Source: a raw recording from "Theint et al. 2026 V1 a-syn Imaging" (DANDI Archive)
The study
Lewy body dementias involve alpha-synuclein aggregates in cortical neurons and impaired visual perception. The authors inject primary visual cortex (V1) of Thy1-jRGECO1a mice with alpha-synuclein pre-formed fibrils, which seed aggregates, or a control solution, and image the awake mice through a cranial window over the following months.

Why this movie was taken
It is one of many recordings collected to compare spontaneous and visually evoked activity. This mouse, awake and head-fixed, faced a black screen 1 month after injection; the file does not say which injection it got. jRGECO1a, a red calcium indicator, brightens in neurons and their processes when they fire; it does not report aggregates. Left: fluorescence in upper layers of V1. Right: rise above baseline (dF/F, each pixel's 30th percentile; black 0%, white +68%) in the same field; faint flickering grain is photon noise. Pixels are 1.1 µm. The clip is a 59.6 s excerpt, 0.4 s per frame (four 10 Hz frames averaged), rigidly aligned and smoothed; brief events are blurred, motion in depth remains, and bleaching is uncorrected. It was not chosen for its content and may be uneventful.

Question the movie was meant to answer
What spontaneous activity, if any, occurs in this field without visual stimulation, where and when?

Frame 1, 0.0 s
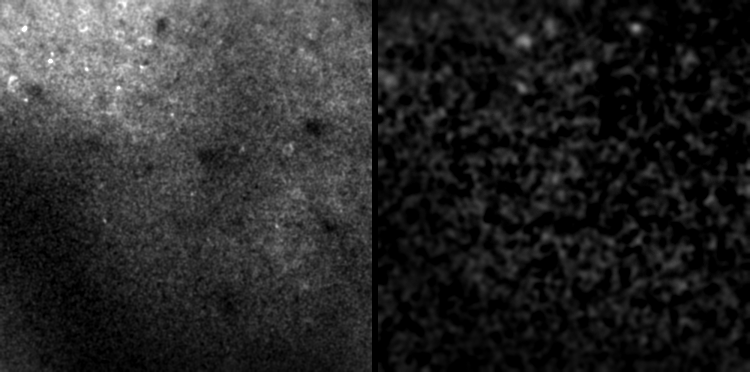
Mouse V1's upper layers contain excitatory pyramidal cells embedded in neuropil, a felt of dendrites and axons. Thy1 drives jRGECO1a in a subset of these neurons. Spikes open voltage-gated calcium channels, and calcium binding brightens the sensor. In Thy1-jRGECO1a V1 it loses half its signal in about 110–180 ms once firing stops (PMC6181368), so a short burst can fade within one or two frames here. Even facing a black screen, awake V1 stays active through recurrent, thalamic and arousal-related input. The recording asks whether cells fire singly, in groups or with the whole neuropil. Synuclein seeds could disturb this by altering synapses or excitability, but this mouse's injection is unknown and aggregates are invisible here.

At the start, the network looks mostly quiet. A few compact spots near one edge of the field rise modestly above baseline, one overlying a bright cell-sized structure, so a few neurons or processes are probably active or still decaying from earlier firing. The close-up area shows only weak, noise-like grain, with no clear cell or neuropil wave. Resting fluorescence shows a few ring-shaped somata, consistent with sensor excluded from nuclei, within diffuse neuropil. Small bright puncta may be processes or sensor accumulated in lysosomes, which jRGECO1a does in V1 neurons and which no longer reports calcium (PMC4846379). Dark patches are probably blood vessels, and the broad dim zone may reflect shading or uneven expression rather than silent cortex.

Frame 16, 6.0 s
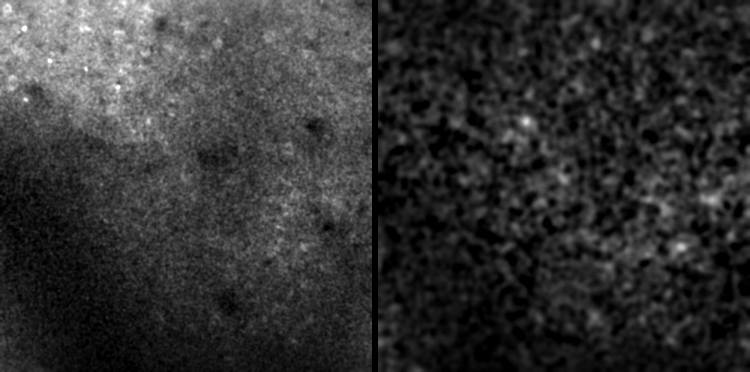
Neurons in this patch of V1 fire in brief, sparse bouts, with a field-wide rise at the end. Single somata are active almost from the start: one near the upper right edge at 0.4–0.8 s and one in the upper middle at 1.6 s, which rises about 50% above its surroundings. From 2.8 s several scattered cells join in. A mid-right soma leads at 2.8 s and is dimmer at 3.2 s, when a mid-field soma is brightest, and an upper-right edge soma builds until 4.0 s. By 4.8 s the field is quiet; one ring-shaped soma on the right flashes at 5.2 s. Such short transients suit a few spikes followed by calcium clearance and sensor unbinding.

The neuropil dips about 5% below baseline at 5.2 s and stands about 8% above it at 6.0 s, across the whole field but most strongly in its middle and right, while a mostly different set of compact sites lights up. Shared recurrent or arousal-related input could recruit dendrites, axons and somata together. In other mouse V1 recordings neuropil fluctuates coherently over at least 200 µm (PMC5519560). A brightness change of the whole image is not excluded by one frame. Nothing here reveals the injection type.

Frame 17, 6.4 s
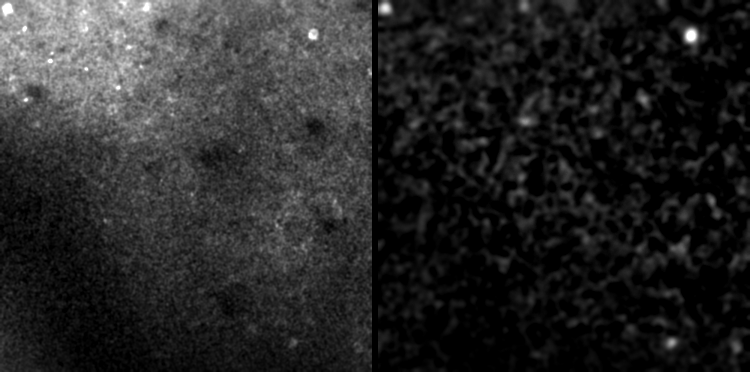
The diffuse rise falls from about 8% to 2% above baseline within one 0.4 s frame, and signal concentrates in a few cells. The strongest is a soma near the upper right edge of the field, barely visible before and now a bright ring around a dim centre, as expected for sensor excluded from the nucleus; it rises about 90% above its surroundings. A second bright soma appears in the upper left corner, and a weaker one near the lower right edge. The ring cell probably fired a burst while most neighbours stayed near baseline, which fits sparse firing on top of a brief, widespread lift.

Two compact sites from 6.0 s, one in the upper middle and one toward the lower right, are still raised but weaker, as expected when calcium clears in place. The speed of the diffuse loss does not rule out neuropil calcium, because the sensor's half-decay in these mice, 110–180 ms (PMC6181368), lets most of a signal disappear in 0.4 s. The rings that brighten here carry the same calcium signal, so their appearance does not by itself show tissue movement; the bright static puncta stay in place. A gradual fade of the ring cell would strengthen the case for spiking.

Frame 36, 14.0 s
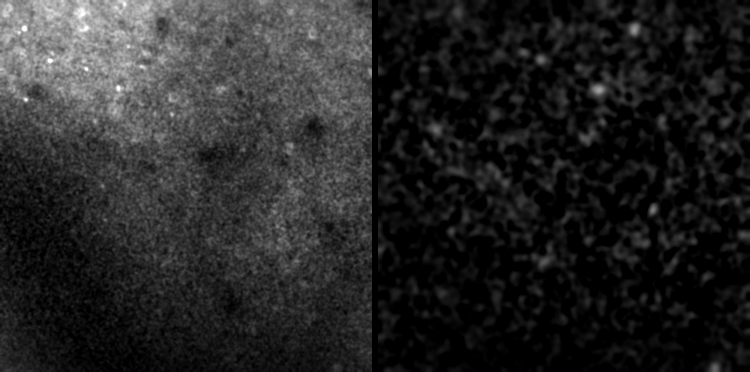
V1 fires sparsely, with a changing handful of cells active at a time and no lasting field-wide rise. The ring cell fades in place, from about 90% at 6.4 s to 60% at 6.8 s and 15% at 7.2 s. That decline over consecutive frames fits a spike burst followed by calcium clearance and makes tissue movement an unlikely cause.

Just below it, another soma builds from 7.2 s, peaks at 8.0 s and fades through 8.8 s, so it probably fired a longer train. A ring-shaped soma mid-right flashes at 8.4 s. At 10.0 s an upper-middle soma and a lower-right soma peak together and dim by 10.4 s. The upper-middle cell active at 1.6 s returns at 10.8–11.2 s as a mid-field soma peaks at 11.2 s, and at 13.2 s another upper-middle soma and the upper left corner soma of 6.4 s are bright. Only several modest sites remain at 14.0 s.

Scattered recurrent or arousal-related input probably brings different neurons to threshold at different times. Neuropil rises only about 4% at 7.6–8.8 s and 6% at 11.2 s, small lifts that accompany, but do not dominate, the somatic firing.

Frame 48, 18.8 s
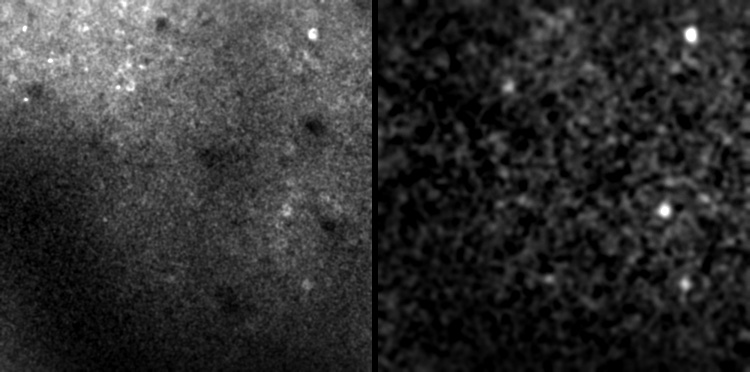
Individual V1 neurons now fire repeated, stronger bouts while most of the patch stays near baseline. The soma near the upper right edge, the ring cell from 6.4 s, climbs from about 50% above its surroundings at 15.6 s to about 100% at 16.0–16.4 s, halves by 16.8 s and is near baseline at 17.2 s. It fires again at 18.4–18.8 s. Recurrence at one site, with a rise over two frames and a fall over two more, fits spike trains followed by calcium clearance.

A second neuron, mid-right, turns on strongly at 18.0 s, peaks at 18.4 s beside a weaker neighbour and a patch of raised neuropil, and is still bright at 18.8 s, when the neighbour and patch have largely faded, so it probably fired longer or more strongly. The patch could contain its own dendrites and local axons, or input shared by the cluster. The upper-middle soma of 13.2 s also fires at 18.4 s, and the one of 1.6 s at 14.8 s.

The neuropil lifts across the whole field by about 8% at 15.6 s, for a single frame, and by about 7% at 18.8 s. Both match the rise at 6.0 s, and each coincides with somatic firing, so shared drive is plausible although not shown.

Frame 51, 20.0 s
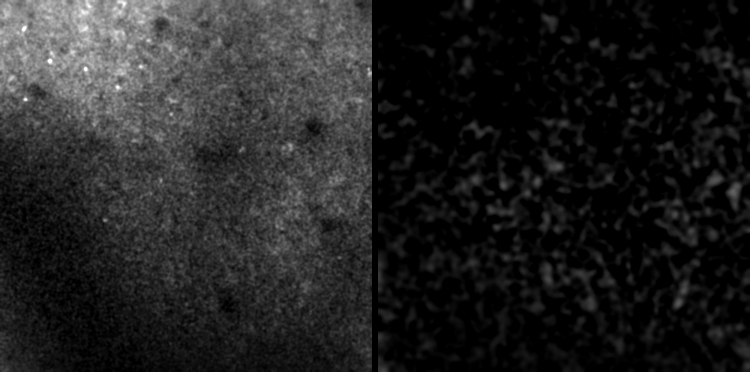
The active bout ends and this patch of V1 falls nearly silent. The ring cell near the upper right edge fades from about 80% at 18.8 s to 36% at 19.2 s, 16% at 19.6 s and baseline at 20.0 s, and the mid-right neuron from about 70% to 22% and then near baseline. Both fade in place over successive frames, as expected when firing stops and calcium is cleared. Meanwhile a few other neurons are active at 19.2 s: the soma near the lower right edge stays lit, a lower-middle site strengthens, and a ring-shaped soma next to the cell active at 18.8 s in the upper left lights up as that cell fades. These signals weaken by 19.6 s, when a diffuse patch of raised neuropil remains near the mid-right site, and only noise-like grain and faint remnants are left at 20.0 s.

The neuropil sinks with the somata, from about 7% above baseline at 18.8 s to 2% below it at 20.0 s, lowest in the upper field. Reduced recurrent or arousal-related drive could let both fall together. The bright puncta keep their places through the decline, which gives a depth shift little support, though a small one is not excluded.

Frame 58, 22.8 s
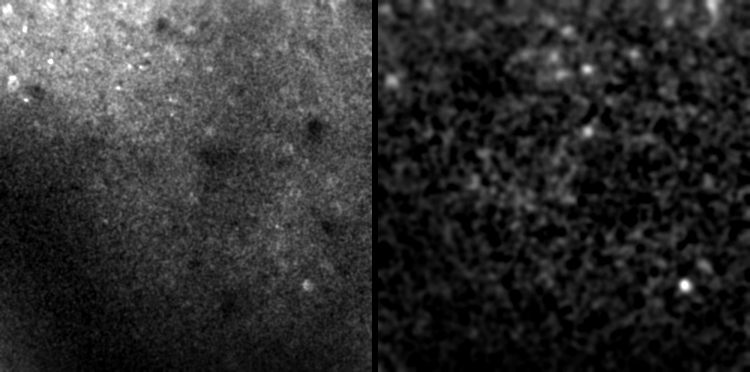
This patch of V1 leaves its quiet spell in two short, sparse bouts, with mostly different neurons active in each. A soma near the lower right edge builds through 20.0–20.4 s, peaks at 20.8 s with an upper-middle and an upper-right site, and fades by 21.2 s; the patch is silent at 21.6–22.0 s. At 22.4 s a mid-field spot and an upper-left soma appear. By 22.8 s the mid-field one persists, joined by a small upper-middle cluster and a very bright soma just above the lower-right cell of 20.8 s. This is the same soma that was lit at 18.8–19.2 s, now bursting more strongly. Brief recurrent or arousal-related drive could bring such changing subsets to threshold.

The neuropil falls about 9% below baseline at 21.6 s, is still 6% below at 22.0 s, and climbs to about 7% above it by 22.8 s, almost evenly across the field. The somata are silent in the trough and return with the climb, as a shared fall and rise in excitation would produce. The uniformity could also come from the optics or from tissue movement, so the depth of the silence is uncertain, but the bright puncta and vessel patches show no matching change in pattern.

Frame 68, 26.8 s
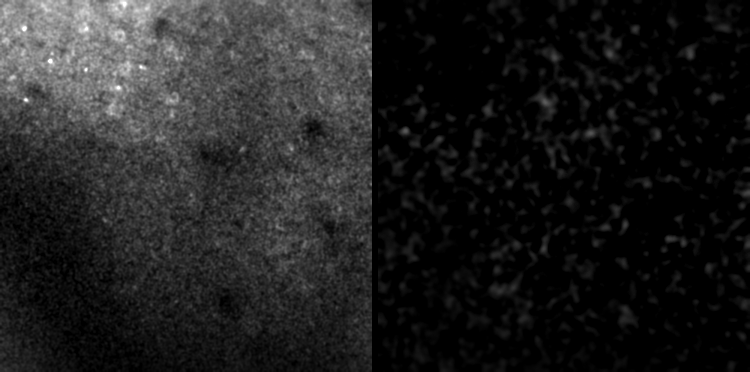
Small, changing sets of V1 neurons keep firing, a sustained neuropil lift develops with them, and the whole patch then drops below baseline. The bright lower-right soma of 22.8 s dips at 23.2 s, recovers at 23.6 s and is fading by 24.0 s, which suggests two bursts. A ring-shaped soma in the upper left is active at 23.2–24.0 s and gone by 24.4 s. The ring-shaped soma at the left edge also fires, around 23.2–24.0 s and again at 25.6 s. A close neighbour of the lower-right soma lights up at 24.8 s, and an upper-left soma near the mid-line reaches the top of the scale at 25.6 s. At 26.4 s a string of upper-middle sites and a lower-right one brighten together.

The neuropil stays about 6–9% above baseline from 25.2 to 26.4 s, longer than the earlier single-frame lifts, then sits about 3% below it at 26.8 s, when the string of cells is dark as well. Shared input ending abruptly would explain both losses, since this sensor can lose most of its signal in 0.4 s. The left-edge ring dims because its own calcium signal ended by 26.0 s, so it is not evidence of a depth shift.

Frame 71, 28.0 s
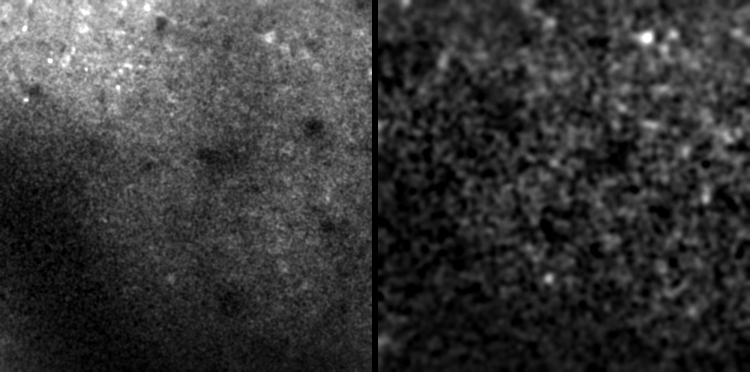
Individual V1 neurons fire one after another while the neuropil recovers from its dip, then overshoots baseline. The soma in the upper left corner, already active at 6.4 and 13.2 s, brightens to the top of the dF/F scale at 27.2 s, against a background only just back at baseline, and fades by half at 27.6 s. At 27.6 s another upper-left soma brightens; at 28.0 s its site is dark, while a soma high in the upper right becomes the strongest signal and a small lower-middle spot joins it. This lower-middle site was also lit at 19.2 s. Each probably fired a short burst, brought to threshold at different times by recurrent or arousal-related input.

The neuropil climbs from 2% above baseline at 27.6 s to about 12% at 28.0 s, its highest level so far, over the whole field and most strongly in the upper right. Shared input to many dendrites and axons could produce this, and the sub-second rise is within the sensor's reach. Few somata are bright at the peak, so much of the signal may come from axons and dendrites of cells outside this plane. Movement or a change in illumination is not ruled out, but static puncta and vessel patches give no clear sign of it.

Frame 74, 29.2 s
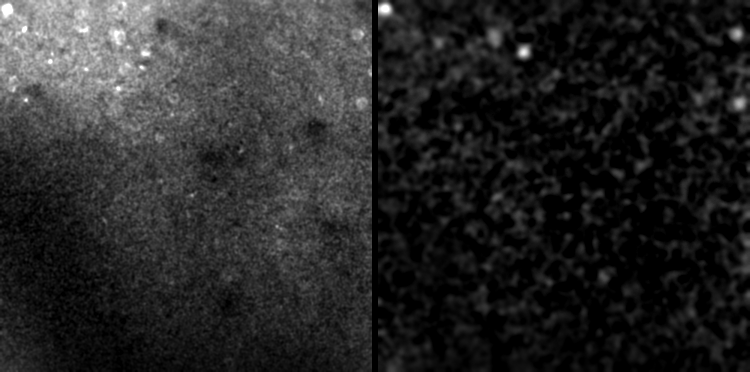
V1 neurons now fire in an overlapping run along the upper part of the field, during a neuropil lift that then ends. The upper-right soma of 28.0 s has dimmed by 28.4 s, as two sites light up near the right edge. One is gone by 28.8 s; the other, at the edge itself, stays bright, joined by a soma above it that reaches the top of the scale, and both ring-shaped cells are dimmer but still in place at 29.2 s. Fading over successive frames fits spike bursts followed by calcium clearance. A pair of upper-left sites also lights up at 28.8 s. One of them is the soma that flashed at 25.6 s, and it is brighter still at 29.2 s, when the corner soma of 27.2 s fires again. Shared recurrent or arousal-related input could bunch these bursts.

The neuropil stays 7–10% above baseline at 28.4–28.8 s, then falls to about 2% at 29.2 s, nearly evenly across the field. Several somata outlast this fall or strengthen through it, so the compact signals are not simply copies of the diffuse one. That makes both upper-left and right-edge cells credible as firing neurons.

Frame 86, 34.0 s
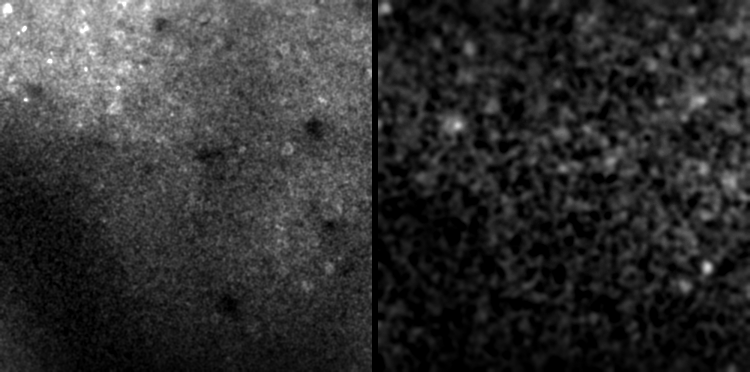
Small, changing groups of V1 neurons keep firing, some briefly and some for seconds, around one deep neuropil dip. In the upper-left pair, one member holds about 60% above its surroundings until 30.4 s and then fades over 30.8–31.2 s, as expected from nearly 2 s of continued spiking followed by calcium clearance. The other returns at 33.2 s as a filled soma at the top of the dF/F scale, dims at 33.6 s and is gone by 34.0 s. The upper-left corner soma stays raised through most of 29.2–32.4 s and brightens again at 33.6 s, so it fires far more persistently than most neighbours. At 31.6 s the mid-right neuron of 18.0–18.8 s is active again, with the lower-right soma; different sites light at 32.4 s.

At 32.8 s the neuropil falls about 11% below baseline everywhere and nearly all somata go dark, then at 33.2 s it stands 5% above as firing resumes. A brief, shared loss of excitation would fit, although one frame cannot exclude a disturbance of the image. At 34.0 s an upper-left site and a lower-right pair are active while neuropil lifts about 7%, most clearly at the upper right, which shared recurrent or arousal-related input could produce.

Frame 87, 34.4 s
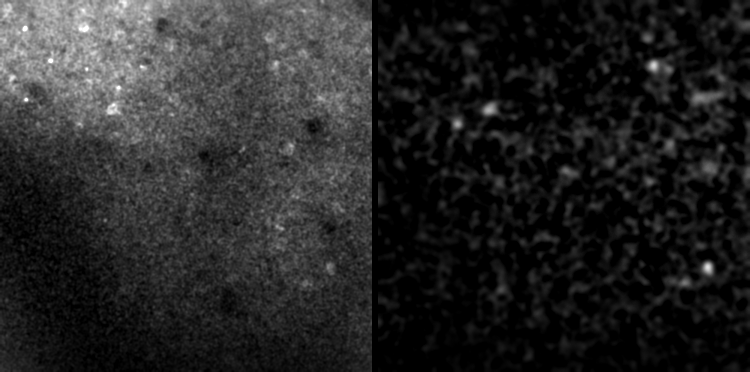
The diffuse neuropil lift falls from about 7% to 1% within 0.4 s, while a few V1 neurons stay active or become stronger. A soma in the upper right, only faintly raised at 34.0 s, becomes one of the brightest cells, with a weaker companion beside it. In the upper left, activity passes between neighbours: the site lit at 34.0 s shrinks and dims as a soma just to its right brightens. This second soma is the ring-shaped cell that was active at 23.2–24.0 s, so its return supports firing. In the lower-right pair, one cell strengthens while the other fades, so the first probably fired longer or more strongly. Local recurrent or shared arousal-related input could bring such neighbours to threshold in turn, but two neighbours switching in one frame may also be coincidence.

The neuropil loss is nearly field-wide and fast, yet within the decay speed of this sensor. Because somata rise or persist while the background falls, the compact signals must come from the cells themselves. A small change of focus could still adjust their brightness, but the stable puncta give no particular reason to invoke one.

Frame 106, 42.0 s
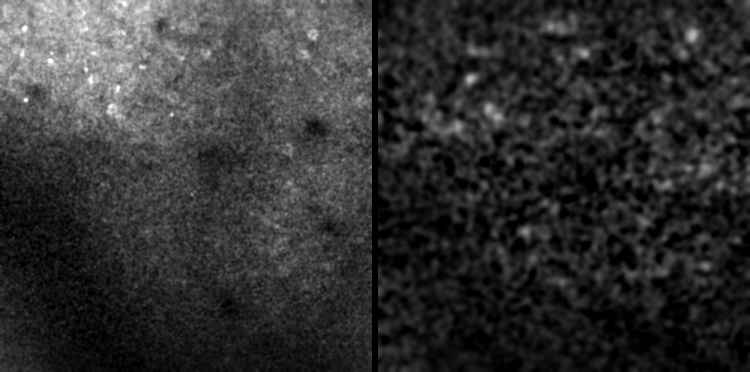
V1 swings between near silence and bouts in which known cells fire again, ending in a weak, widespread rise. The neuropil sinks about 8% below baseline at 35.2 s, with almost no active cells. At 36.0 s it stands 6% above, and a new set of somata is bright: one at the upper edge on the right, one upper-left and one mid-field. The upper and mid-field cells are still lit at 36.4 s. A second quiet spell, 6% below baseline, follows at 37.2 s.

At 37.6 s the upper-right ring cell of 6.4, 16.4 and 18.8 s bursts again, with the upper-left soma of 28.8–30.4 s. At 38.0 s the lower-right soma of 22.8 s reaches the top of the scale as neuropil climbs, and its neighbour from 34.4 s is active at 38.0–38.4 s and again at 40.4 s. The left of the two upper-left neighbours returns at 38.0–38.4 s, and a right-edge soma at 41.2–41.6 s. These returns show that a limited set of cells is recruited repeatedly, probably by recurrent or arousal-related input.

At 42.0 s neuropil lifts about 8% over the whole field while the ring cell and the right upper-left neighbour brighten modestly. Shared input could cause this; the somata are too dim to show much about it.

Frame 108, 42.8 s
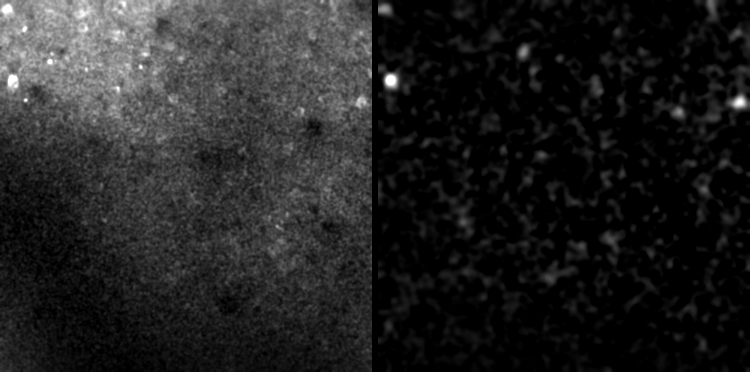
Several widely separated V1 neurons fire together as the weak neuropil lift collapses. By 42.4 s a ring-shaped soma at the left edge, near the upper-left corner of the field, reaches the top of the dF/F scale. The right-edge soma, already active at 41.6 s, brightens again, and the upper-left soma of 37.6 s and the upper-left corner soma rise more modestly. All four stay lit at 42.8 s, when the right-edge cell is brighter still, so it probably kept firing or fired more strongly. Recurrent or arousal-related input could bring such widely separated cells to threshold together. The left-edge ring fired around 23.2–24.0 s and at 25.6 s, and the right-edge soma at 28.4–29.2 s, so both are repeatedly active neurons.

The neuropil falls from about 8% above baseline at 42.0 s to 3% and then to 2% below it, almost everywhere. These four somata hold or strengthen while the background drops, so their signal is their own rather than a field-wide brightening. The fall itself could be the end of shared input; static puncta do not change with it in a way that points to a depth shift.

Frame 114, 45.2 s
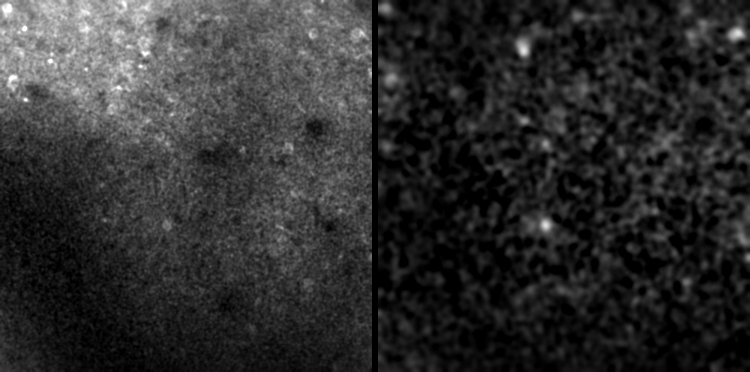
V1 neurons pass through a near-silent spell and resume firing as the neuropil climbs. The left-edge ring cell dims in place over 43.2–43.6 s and is near baseline by 44.0 s, as expected when calcium clears after a burst. The right-edge soma drops to a weak remnant at 43.2 s but returns at 44.4 s, about 90% above its surroundings, halves at 44.8 s and is gone by 45.2 s, so it fired two separate bouts. The upper-right ring cell of 6.4 s and later bouts peaks again at 44.8 s, together with the upper-left soma of 42.8 s. By 45.2 s the ring cell has dimmed, its right-hand neighbour and a mid-field soma are active, and the upper-left soma is still lit.

The neuropil sinks to about 11% below baseline at 44.0 s, over 1.2 s and across the whole field, while no compact cell other than the fading left-edge ring is active. It then recovers to near baseline at 44.4 s and to 6% above it by 45.2 s, as firing returns. This slow, ordered swing, shared by neuropil and somata, is what a loss and return of recurrent or arousal-related input would produce. Steady puncta make a depth shift a weaker explanation, though small movement is not excluded.

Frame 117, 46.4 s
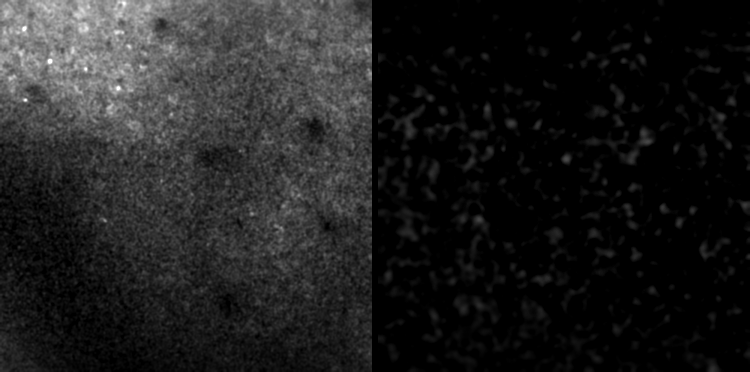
V1 firing winds down within about a second, and the whole patch then sinks below baseline. The mid-field soma of 45.2 s dims in place, from about 50% to 36% at 45.6 s and baseline at 46.0 s, and the upper-left soma and the upper-right cell beside the ring cell follow the same course. A soma at the lower right edge lights up only at 45.6 s. Short bursts followed by calcium clearance would fit, as recurrent or arousal-related drive wanes.

The neuropil falls in steps, from 6% above baseline at 45.2 s to 4%, near baseline, and 5% below it at 46.4 s, when only scattered grain remains. Somata and neuropil therefore decline together, over longer than the sensor's own decay, which favours a gradual loss of shared input over one sudden disturbance. A patch of neuropil in the upper left, beside a vessel, stays weakly raised at 45.6–46.0 s after the cells have faded; it could be local axons or dendrites still active, but it is too faint to assign. With no measure of movement in depth, the size of the final dip remains uncertain.

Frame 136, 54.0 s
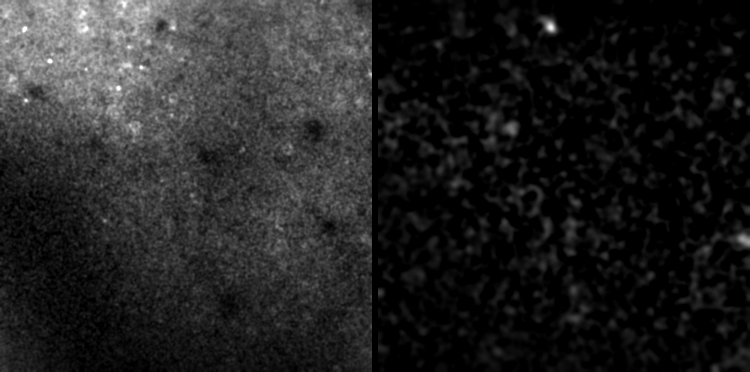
V1 resumes firing after the dip, with overlapping sets of neurons and several familiar cells among them. An upper-middle soma, a right-edge soma and a lower-right soma brighten from 47.2 s and peak at 47.6 s; the lower-right one fades over 48.0–48.4 s, as expected when calcium clears, while the other two stay active for over a second. At 48.8 s many cells are lit at once: the upper-left corner soma, at the top of the dF/F scale, the lower-right soma of 22.8 s, an upper-right soma, two right-edge cells and others. The corner soma then stays raised until about 50 s.

At 50.8 s the upper-right soma of 48.8 s, about 110% above its surroundings, gives one of the strongest bursts of the clip. The left-edge ring, the upper-right ring cell and the lower-right soma join at 51.2 s, and a soma right of the mid-line peaks at 51.6 s with the corner cell. A mid-right pair follows at 52.0 s, a mid-field soma at 52.4 s, the ring cell at 52.8 s and an upper-middle soma at 53.6–54.0 s. Recurrent or arousal-related input probably recruits these subsets.

After a 4% lift at 46.8 s the neuropil stays within about 4% of baseline, so this dense run of somatic firing needs no large field-wide event.

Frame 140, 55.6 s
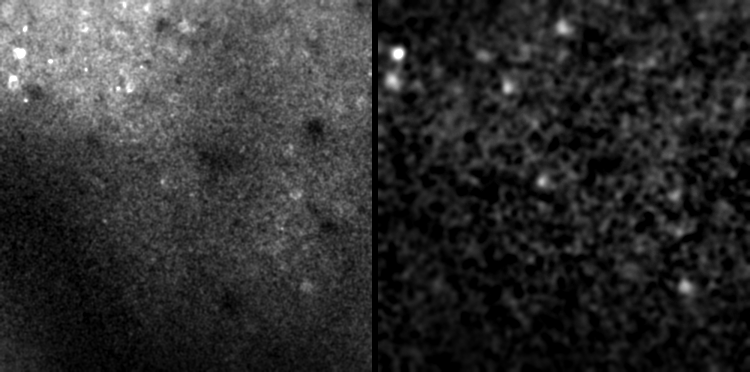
V1 neurons go from near silence into a denser run of firing, recruited in overlapping order. The two cells active at 54.0 s are lost by 54.4 s as neuropil sits slightly below baseline. At 54.8 s several upper-left sites light up; the brightest dims in place from about 70% to 46% at 55.2 s and 30% at 55.6 s, as expected when calcium clears after a burst. The right-edge soma of many earlier bouts rises at 54.8 s, peaks near 80% at 55.2 s and falls to about 26% at 55.6 s, another short burst. A soma near the upper-left edge rises in two steps, from a modest ring at 55.2 s to a filled body at the top of the dF/F scale, which suggests continued firing. Just below it the left-edge ring cell of 42.4 s joins at 55.6 s, with upper-middle, mid-field and lower-right cells, among them the lower-right soma of 22.8 s.

Neuropil climbs steadily, from about 2% below baseline at 54.4 s to 7% above it at 55.6 s, as more cells become active. Parallel recruitment of somata and neuropil over four frames fits a shared recurrent or arousal-related drive better than any single jump in the image, although the drive itself was not recorded.

